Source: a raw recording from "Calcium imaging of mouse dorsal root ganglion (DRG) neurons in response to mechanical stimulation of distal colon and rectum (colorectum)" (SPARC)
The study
Colorectum, spinal nerves and DRGs (T12 to S1) are removed together and kept in 32–34°C Krebs solution. The colorectum is distended, sheared by fluid flow, then perfused with chemicals while one whole DRG is imaged, to characterise colorectal afferents and locate them among ganglia.

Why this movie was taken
It is one of many recordings, not chosen for what it shows. T13 DRG, male mouse, 20.8 weeks, zymosan group. The stimulus, read from the file name, is mucosal shear (20–30 ml/min in the record); onset times are not recorded. VGLUT2 sensory neurons express GCaMP6f (brighter when calcium rises); only a small share of a ganglion's neurons serve the colon. Widefield. Top: fluorescence, reduced in size. Bottom: same field, aligned, each spot's rise over baseline relative to its surroundings (black none, white 4%), lightly smoothed; it hides field-wide changes, and focus shifts, movement or debris can light it up. Rings or crescents there when tissue shifts are probably dust. 175 frames, 0 to 34.8 s, one kept in 12, so brief events can be missed. The record's frame rate and pixel size do not fit this file; scale unknown.

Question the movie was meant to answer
Do any neurons in this ganglion change calcium during the recording, and if so which, when and for how long?

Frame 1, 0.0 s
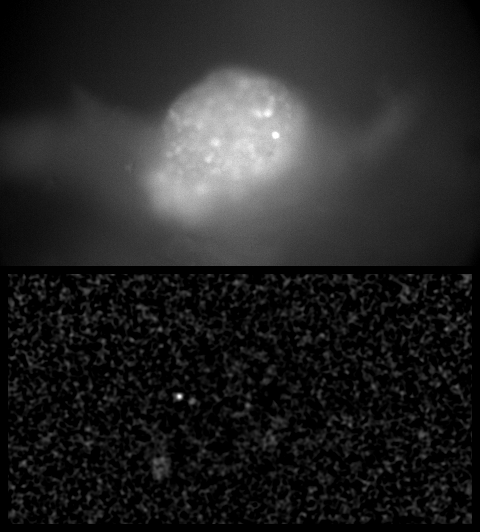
This is a whole mouse T13 DRG, a packed cluster of sensory neuron cell bodies, with faint, out-of-focus tissue extending from both sides that is probably its root and spinal nerve. Each neuron has an axon running from a peripheral target to the spinal cord. When a colorectal ending is deformed, mechanically gated channels depolarise it, and spikes invading the soma open voltage-gated calcium channels, so GCaMP6f brightens within a fraction of a second and fades more slowly as calcium is cleared. Fluid shear over the mucosa tests for such afferents; zymosan, which causes colorectal hypersensitivity in other mouse studies (PMC3477568), may have sensitised them.

Most of the ganglion is quiet at this moment. One compact, soma-sized spot near one lateral margin is clearly above its baseline, with a weaker neighbour just inward and a doubtful third deeper in the ganglion. The first is probably a neuron already holding raised calcium, but whether it is falling, firing steadily or responding to shear cannot be told without an onset time. The other bright somata in raw fluorescence show no comparable rise, so their brightness probably reflects more indicator or higher resting calcium; the very brightest is saturated and could not show one. A broad, faint patch at the blurred lower end could be deep, defocused cells or a focus shift.

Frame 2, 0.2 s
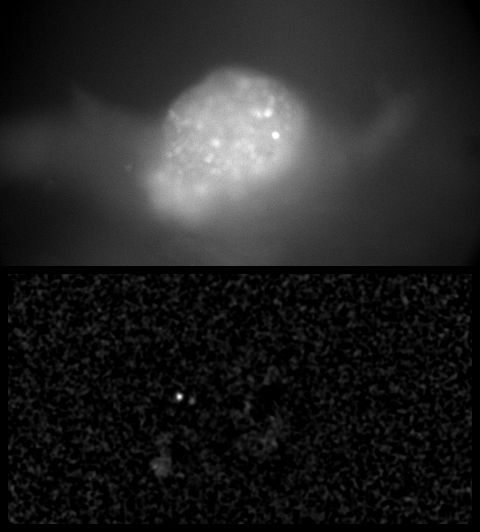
The same marginal neuron still holds raised calcium, with no clear rise or fall over 0.2 s. Its spot and the weaker one just inward stay in place at about the same strength while the background grain around them changes, so both are more likely real somata than noise. The weaker one could still be a second cell or scattered light from the first. In other neurons, GCaMP6f begins to fade within a few tenths of a second after a brief burst, so a steady signal hints at continued firing or slow calcium clearance, but this interval is too short to choose.

The doubtful third spot has lost its compact shape, which weakens the case for a responding cell there. Faint, broad patches now show at the lower end and along the opposite margin, beside a darker area near the brightest soma. Their shapes follow the ganglion's edge rather than single cells, so a slight tissue or focus shift is likelier than neuronal recruitment.

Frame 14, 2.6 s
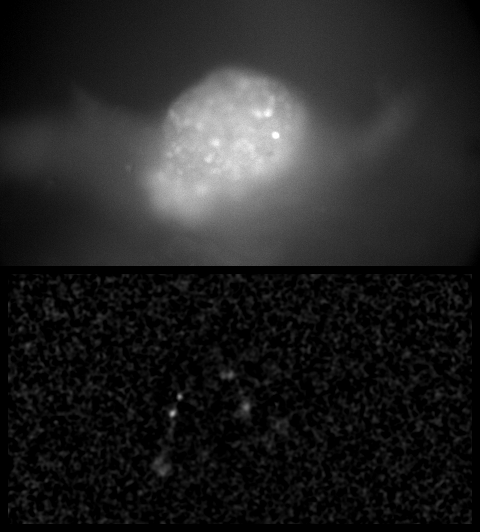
The marginal neuron is losing calcium while a second soma, next to it along the same margin, takes it up. The first dims in place from the start, from about 7% to 4% above its baseline by 2.4 s, so clearance outpaces entry, but more than half its elevation remains and its firing has probably slowed rather than stopped. The second becomes distinct near 1 s, climbs for about another second and then levels off as the brighter of the two. A rise this gradual suggests spikes adding up in a train rather than one brief burst. The two coexist as separate, fixed spots, so this is not one cell moving, though slow focus drift could contribute.

The weak inward neighbour has faded. The doubtful deeper spot has strengthened since about 2 s, reviving the case for a responding neuron there, and a faint pair has just appeared nearer the upper part of the ganglion. Staggered timing could reflect different thresholds to shear or ongoing activity; without an onset time, neither is established. The broad lower patch persists without resolving into cells.

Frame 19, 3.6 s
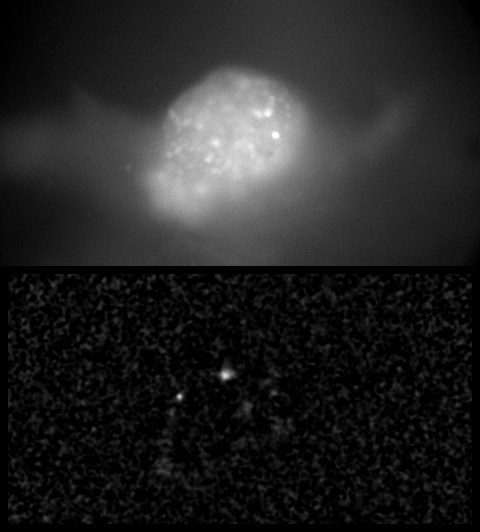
The ganglion's activity passes to a different neuron: a soma in its upper part takes up calcium steadily for the whole second and ends as the strongest signal. The faint pair merges by about 3 s into one peak with a soft skirt, so this is probably one active cell blurred by overlying tissue, though two adjacent cells remain possible. A climb this long, with no plateau yet, fits a continuing spike train.

The second marginal neuron loses most of its signal over roughly 0.8 s, as expected if firing stopped or slowed and pumps and mitochondria cleared the calcium. Its neighbour, the first one, brightens again, probably because its firing picks up. Opposite changes in adjacent cells argue against a shared focus shift.

The deeper spot fades without a sharp outline, leaving that cell uncertain. A small new spot on one flank of the brightest soma is paired with a dark edge, suggesting slight movement rather than calcium entry.

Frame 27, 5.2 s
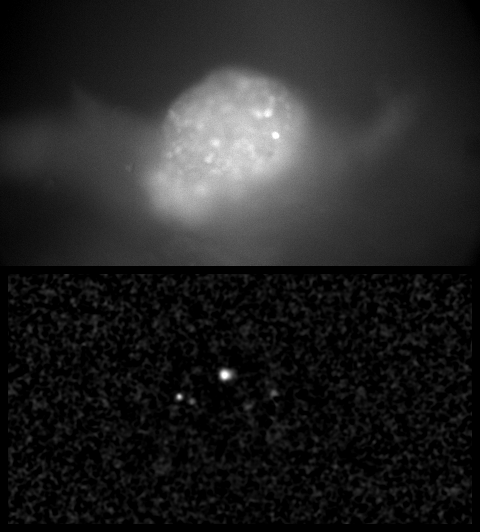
The upper neuron goes from accumulating calcium to balancing it. Its signal climbs until about 4.5 s, then holds near 6% above baseline to 5.2 s, so entry and clearance have come roughly level about two seconds after the signal appeared. Sustained spiking is the likeliest cause: in colorectal DRG imaging of this kind, GCaMP6f separates single spikes up to 4 Hz and fuses them into a raised level at 8 Hz (PMC6513768), although sparse sampling here would also hide slower spikes. The signal tightens into a compact soma with a weak shoulder on one side, which could be an adjacent cell or scattered light.

The first marginal neuron holds an almost constant signal, consistent with steady firing balanced by clearance, while the second keeps only a weak residue. Just inward of the first, a weak spot returns just before 5.0 s and strengthens by 5.2 s. Because the first cell does not brighten with it, scattered light is now a poor explanation, and a separate neuron is probably starting to respond.

The deeper spot and the broad lower patch fade while the compact somata persist, so slight tissue or focus movement still best explains the patch. The faint spot on the flank of the brightest soma persists but remains doubtful.

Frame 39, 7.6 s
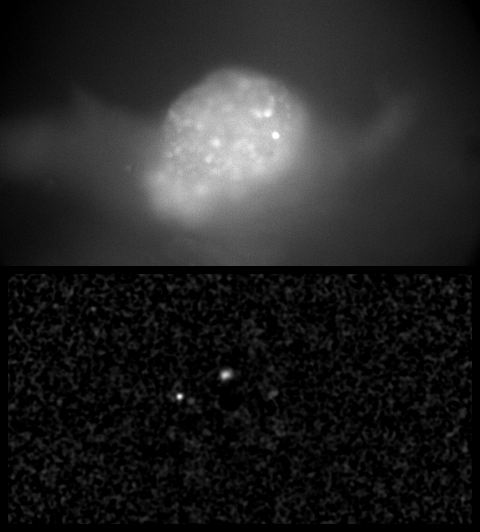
The upper neuron leaves its plateau and begins to clear calcium. Its signal stays level until about 6.8 s, then weakens at 7.2 and 7.6 s, so clearance now exceeds entry, probably because firing has slowed or stopped. It has been elevated for about five seconds, which fits a prolonged spike train better than one brief burst. As the core dims, the signal looks broader and less centred, so the shoulder may be a separate adjacent cell fading less, or scattered light.

The first marginal neuron does not share this decline; it stays elevated and is slightly brighter at the end, implying continued firing and arguing against a general loss of focus. Its inward neighbour holds a steady, weaker elevation until about 7.2 s, then dims. The second marginal neuron finishes its recovery by about 6 s, a slow tail that suggests a little residual firing or slow clearance after its peak.

A smooth dark patch below the upper neuron could be a cell falling below its baseline, but slight tissue movement could also produce it.

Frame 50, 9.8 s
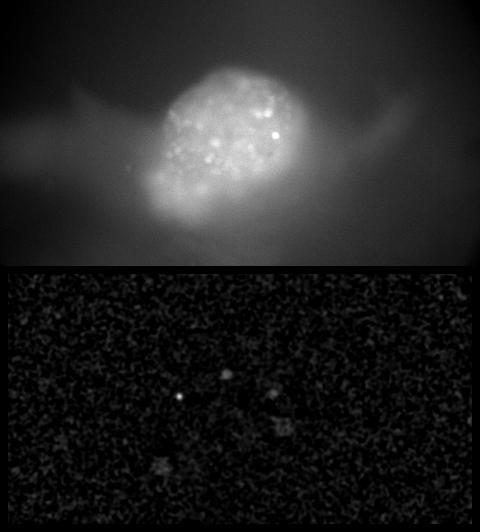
The upper neuron continues to recover: its signal falls gradually over these two seconds and is still above baseline at 9.8 s. In other neurons GCaMP6f fades faster than this after a brief burst, so firing is probably tapering rather than stopping abruptly, or calcium left by the long train is cleared slowly. The signal briefly looks two-lobed, and what remains is a rounder glow, which keeps a second, adjacent cell possible.

The first marginal neuron stays strongly elevated with only a slight dip at the end, most simply explained by continued firing. Its inward neighbour is nearly silent again by about 9 s, ending a weak response of roughly four seconds.

Two diffuse patches emerge, one at the margin below the brightest soma from about 8 s and one at the lower end from about 8.8 s. Their different onsets and limited size would fit deep, defocused neurons starting to respond, but slight tissue movement at the ganglion's blurred edge could also produce them.

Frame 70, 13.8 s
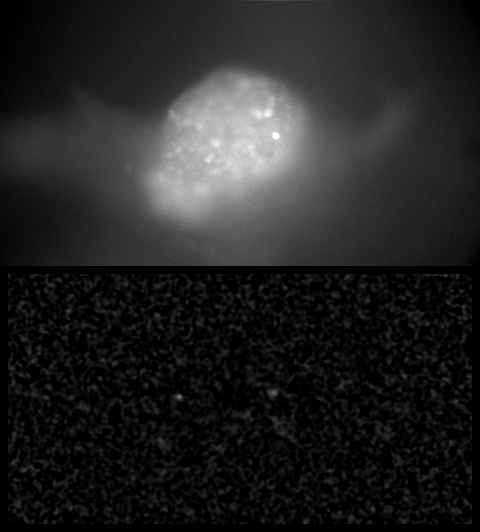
The upper neuron nearly completes its recovery while another neuron, in the lower central part of the ganglion, begins to take up calcium. The upper soma fades to about 1% above baseline by 11.8 s, after about nine seconds of elevation, and gives only a small, short rebound near 12.6 s; no second cell remains lit in its shoulder. The new soma starts just before 10.0 s, peaks near 10.4 s at nearly 4%, weakens by 12 s and rises modestly again near 13 s. Its calcium never quite returns to baseline between these peaks, so it is probably firing unevenly rather than in fully separate bursts. Its fixed place favours a real neuron.

The first marginal neuron stays high until about 12.8 s, then loses nearly half its signal over the next second, so its firing has probably slowed.

The lower-end patch fades. The patch below the brightest soma stretches along the ganglion's margin, which now favours tissue movement over a deep responding cell.

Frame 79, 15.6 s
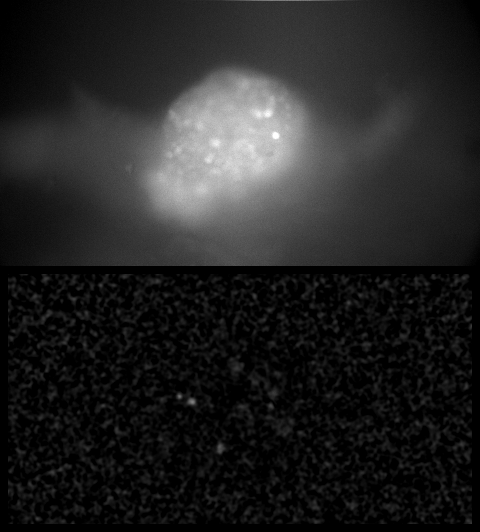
Two neurons take up calcium while the first marginal neuron continues to recover. The soma just inward of that cell, probably the neighbour active earlier, appears faintly at 14.0 s, is clear by 14.4 s and then holds nearly level to 15.6 s. This fast rise and plateau suggest that spiking began abruptly and has continued. The first marginal neuron dims until about 15.0 s and then stays at roughly half its earlier elevation, so its firing has probably slowed rather than stopped. The opposite changes in the two cells strengthen the case that they are separate neurons, not one cell and its scattered light.

The lower central soma, still partly raised, gains calcium again from about 14.4 s, is well defined by 15.2 s and remains active at 15.6 s. The gain is modest, so its firing is probably waxing and waning.

A broad glow returns in the upper ganglion near 15.0 s. It could be the upper neuron resuming weakly, a deeper cell or slight movement. The doubtful spot on one flank of the brightest soma weakens, and a different small spot appears on the opposite flank by 15.6 s, perhaps a neuron starting to respond. The nearby marginal patch stays diffuse.

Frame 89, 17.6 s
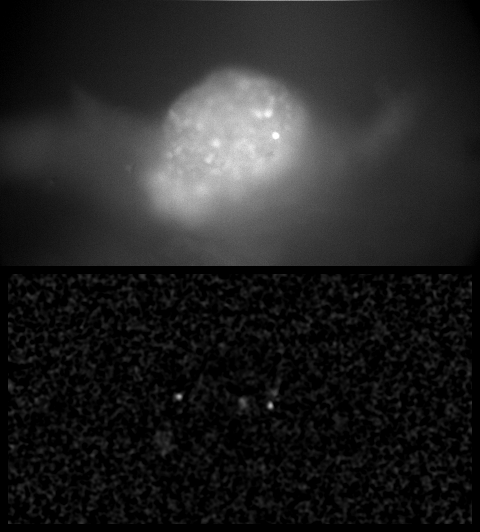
The two adjacent marginal neurons trade activity again. The first takes up calcium steadily from 15.6 s to about 17.0 s and stays strongly raised to 17.6 s, so it has probably resumed faster firing. The soma just inward dims from about 16.2 s and is weak by 17.2 s, as expected when spiking slows or stops and calcium is cleared. This reversal, with both cells fixed in place, is hard to explain by focus drift and supports separate neurons, each firing in repeated episodes. The lower central soma also recovers, nearly gone by 17.6 s, ending almost eight seconds of uneven elevation.

The newer spot, on the flank of the brightest soma opposite the older doubtful one, becomes compact and strong by 17.6 s. In raw fluorescence it is a small separate bump outside that soma's edge, while the bright soma itself stays in place, so a neuron starting to respond is likelier than displacement. The older spot persists faintly, with a streak beside it.

A central patch appears from 16.0 s and changes shape beneath a darker area. No tissue shift accompanies it, so a defocused neuron taking up calcium is as likely as movement. The diffuse lower-end patch also returns, without resolving into a cell.

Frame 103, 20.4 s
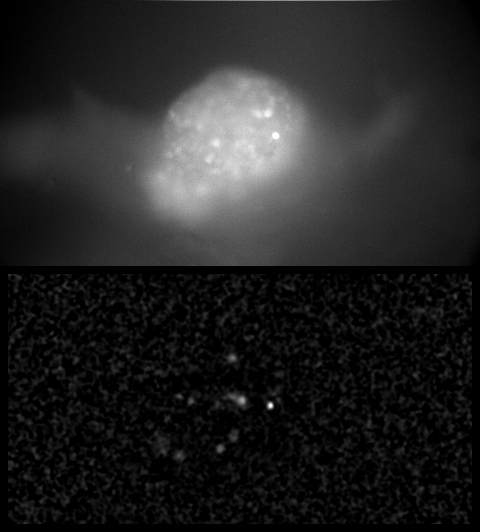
Several neurons are recruited one after another over about two seconds, the broadest activity so far. The weaker of two lower central somata gains signal from about 18.5 s, a soma above the earlier upper neuron from about 19.2–19.6 s, the stronger lower central soma just before 20.0 s, and a soma toward the lower end begins to climb at 20.4 s. A shared stimulus reaching afferents with different thresholds could do this, as could chance overlap of ongoing firing. The tissue barely shifts and sharpness is steady meanwhile, so a focus change is a poor explanation.

The first marginal neuron falls to about half its earlier elevation by 20 s and then holds there, so it is probably still firing slowly. Its inward neighbour brightens again from about 19.4 s.

The spot on the flank of the brightest soma peaks near 18.8 s, dips slightly and stays compact and fixed while nearby streaks and patches come and go. That favours a separate neuron firing steadily. The central patch widens after 18 s and gains a compact core at 20.4 s, strengthening the case for one or two active cells there.

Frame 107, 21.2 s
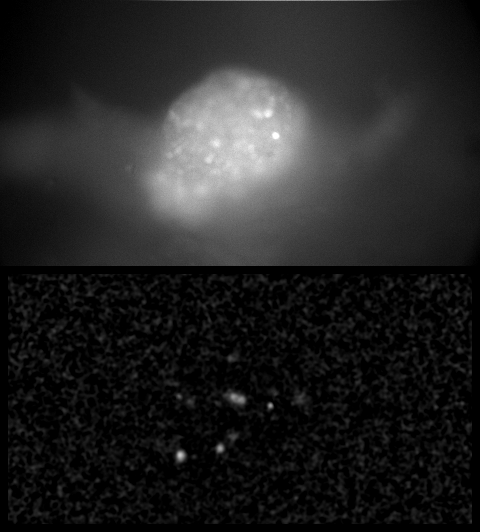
The lower-end neuron takes up calcium steadily and becomes the strongest signal in the ganglion, while other members of the recently recruited group go different ways. Its soma brightens through the whole interval, so entry still exceeds clearance, probably because spikes are adding up in a continuing train. The stronger lower central soma rises more modestly and its neighbour stays weak, while the upper soma loses about half of its signal. Such divergence weakens a shared focus shift as the whole explanation; if they had a common trigger, their firing soon separated.

The spot on the flank of the brightest soma weakens quickly after 20.6 s without moving but remains above baseline, which fits a neuron whose firing has slowed. The inward marginal neuron dims again, and the first keeps its reduced but steady elevation.

The central patch evens into two adjacent lobes, perhaps two neurons, but movement remains possible. A diffuse glow at the opposite margin from 21.0 s resolves no cell.

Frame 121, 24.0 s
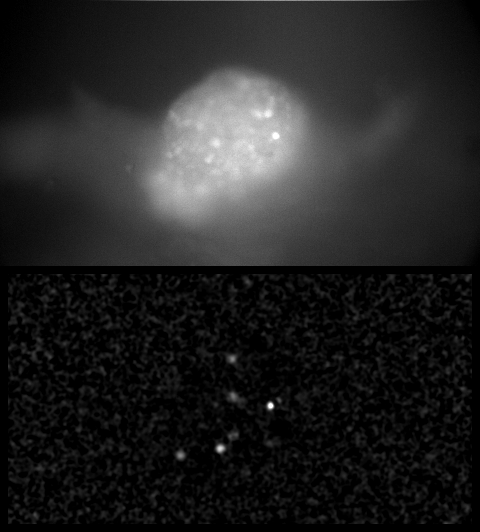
The lower-end neuron reaches its peak and begins to recover while the stronger lower central soma keeps gaining calcium. The first brightens until about 21.8 s, then dims steadily but remains above baseline at 24.0 s, so its firing has probably slowed and clearance now leads. The second climbs gradually over the same period, consistent with a continuing train. Their opposite courses strengthen the case for independent firing, even if their onset was shared.

The spot on the flank of the brightest soma stays weakly raised until about 23.2 s, then climbs to one of the strongest signals by 23.6 s and holds. Neither the tissue nor the bright soma's outline shifts at that moment, so a neuron there probably fires faster again.

The upper soma slowly regains a modest signal. In the central patch, the lobe nearer the brightest soma fades while the other dims only slightly, as two separate cells would. Both marginal neurons fall silent, or nearly so, by 24 s; for the first, this ends an elevation that had lasted since the recording began. The opposite-margin glow peaks near 22.2–22.6 s and fades, perhaps a deep neuron or passing movement.

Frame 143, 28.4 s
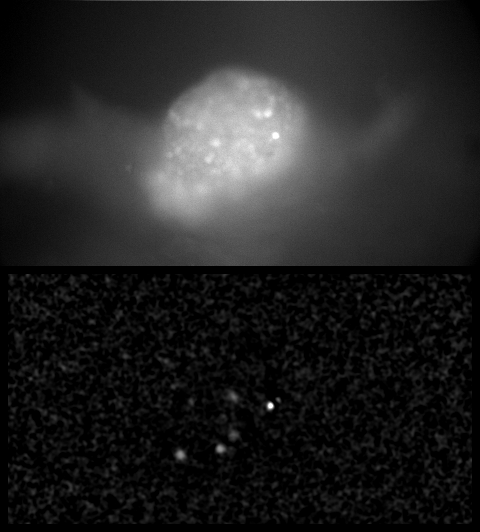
The lower-end neuron recovers most of the way and then fires again, so its calcium rises in repeated episodes. Its soma dims to a low point of about 1.5% above baseline near 27.2 s and is climbing again by 28.0 s, reaching a clear signal at 28.4 s. The renewed climb is about as gradual as the first, which fits another spike train building up.

The stronger lower central soma stays high until about 27.0 s, then weakens modestly as its firing probably slows, while its weak neighbour changes little. The upper soma holds to about 25.6 s and is nearly silent by 28 s. The inward marginal neuron begins to brighten again at 28.2–28.4 s. The tissue shifts slightly near 26.6 s without any compact soma switching on or off then, so these separate courses again favour independent firing over movement.

The farther lobe of the central patch persists weakly, so a defocused active cell there is plausible. The opposite-margin glow returns around 24.8 and 26.2 s, then fades; a deep neuron or movement fits. The spot on the flank of the brightest soma stays strong; a faint partner across that soma is hard to interpret because the soma itself is saturated.

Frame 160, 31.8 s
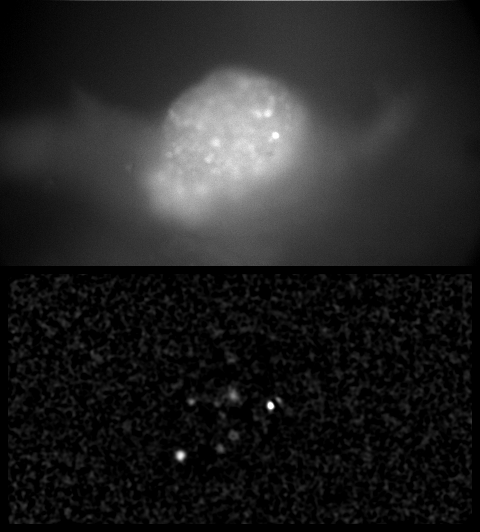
The lower-end neuron is in a second sustained episode: calcium climbs sharply from 28.4 s to about 29.6 s, then stays near its new high through 31.8 s. A brief burst would probably have begun to fade by now, so this is probably a continuing spike train, with entry roughly balancing clearance.

The stronger lower central soma keeps losing calcium and is only modestly raised by 31.8 s, probably because its firing is tapering. Its opposite course to the lower-end cell argues against a shared focus change. Its weak neighbour changes little and the central patch brightens slightly. The upper soma gives a weak, brief return near 31.2 s.

The first marginal neuron's inward neighbour is active again: it is already raised at 28.8 s, dips near 29.8 s and strengthens from 30.4 s, then holds, so it has probably resumed firing in two steps. The first marginal neuron stays silent beside it.

The spot on the flank of the brightest soma stays strong, and its partner lengthens into a crescent that may come from that saturated soma. The spot is still a separate bump beside an unmoved soma, which continues to favour a firing neuron.

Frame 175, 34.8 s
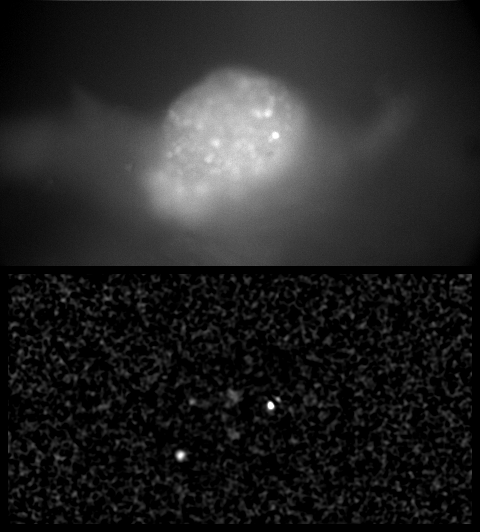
The lower-end neuron keeps its calcium high to the end of the recording, about seven seconds after this episode began. Its compact soma shows no clear decline, so entry still roughly balances clearance, most simply through continued firing; when it stops is not captured. The stronger lower central soma fades to a trace by about 33 s, while its weak neighbour remains faintly raised. The inward marginal neuron also stays active to the end, an episode of more than six seconds.

The central patch and the spot on the flank of the brightest soma persist. The latter keeps strengthening to about 13% above its starting level in raw fluorescence, probably a neuron, although its saturated neighbour keeps this short of certain.

Overall, a scattered minority of neurons change calcium, in episodes from about three seconds to more than twenty, several repeatedly, while most stay quiet. This staggered activity could be shear-evoked, spontaneous or from non-colonic afferents; without stimulus timing, the movie cannot separate these.

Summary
This T13 ganglion holds sensory neuron somata whose axons link peripheral targets to the spinal cord. Spikes reaching a soma open calcium channels, so GCaMP6f brightens; pumps and mitochondria then clear the calcium and it fades. Most neurons stayed quiet. A first marginal neuron was raised from the start until about 23.5 s, rising and falling within that time. Its inward neighbour was active in repeated episodes: at the start, about 5–9, 14–18, 19–24 and 28 s to the end. A second marginal neuron peaked near 2.2 s and was quiet by about 6 s. An upper neuron climbed from about 2.6 s, held a plateau near 4.5–6.7 s and was nearly recovered by 12 s. A lower central neuron was unevenly raised from 10 to 17.5 s and again from 20 s, fading to a trace by 33 s. Between 18.5 and 20.4 s several somata were recruited in turn, then diverged: the lower-end neuron peaked near 21.8 s, fell to a low point near 27 s, and rose again to the end.

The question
Partly answered. Some neurons do change calcium: about eight somata show compact, fixed, separately timed rises of about 2–7% in raw fluorescence, above the variation of quiet spots in the same ganglion. The clearest are the first marginal neuron (0.0 and 5.2 s frames), upper neuron (5.2 s), inward marginal and lower central neurons (15.6 s), and lower-end neuron (21.2 and 34.8 s). The second marginal neuron is clear at 2.6 s. A spot on the flank of the brightest soma, strong from 17.6 s, is probably another neuron: it is a separate bump beside a soma that does not move, though that soma is saturated. The two-lobed central patch and the opposite-margin glow are less certain. Durations are approximate, since the frame rate is uncertain and some episodes are cut off by the recording's ends. The movie cannot show whether shear caused any response. Most rises took one to two seconds, slower than the 3% rise within 0.2 s used to score colorectal DRG responses in a related preparation (PMC6513768), so shear-locked bursts are not evident.

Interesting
1. The first marginal neuron and its inward neighbour change in opposite directions from about 14 to 17.6 s, but not consistently before or after, and over the whole recording their relation is no stronger than chance. I am fairly sure they are separate cells and have no good evidence that they interact. Satellite glia coupled by gap junctions can raise neuronal excitability (PMC4602093), so cross-correlation over longer recordings, then gap-junction block, would be a fair test.

2. Several somata are recruited over about two seconds before 20.4 s, then diverge. A shared trigger, such as shear onset or a colonic contraction, could reach afferents with different thresholds; chance overlap is the alternative. Almost no tissue shift or sharpness change accompanies it, so focus is an unlikely cause, but confidence in a shared trigger is low. Recording flow and colonic pressure with calcium, over repeated shear trials, would test it.

3. The lower-end, lower central and inward marginal neurons repeat their episodes, suggesting intermittent spike trains. In other recordings of this ganglion, the positions of the upper neuron and some marginal neurons also light up, at other times, during another shear run and probable distension. The same cells are therefore probably active across stimuli, which fits either ongoing firing or broadly tuned, perhaps sensitised afferents. Axons cut in dissection could also fire spontaneously. I am fairly confident of the recurrence but not its cause. No-flow recordings, colonic retrograde labelling, saline controls and blocking conduction from the colon would separate these.

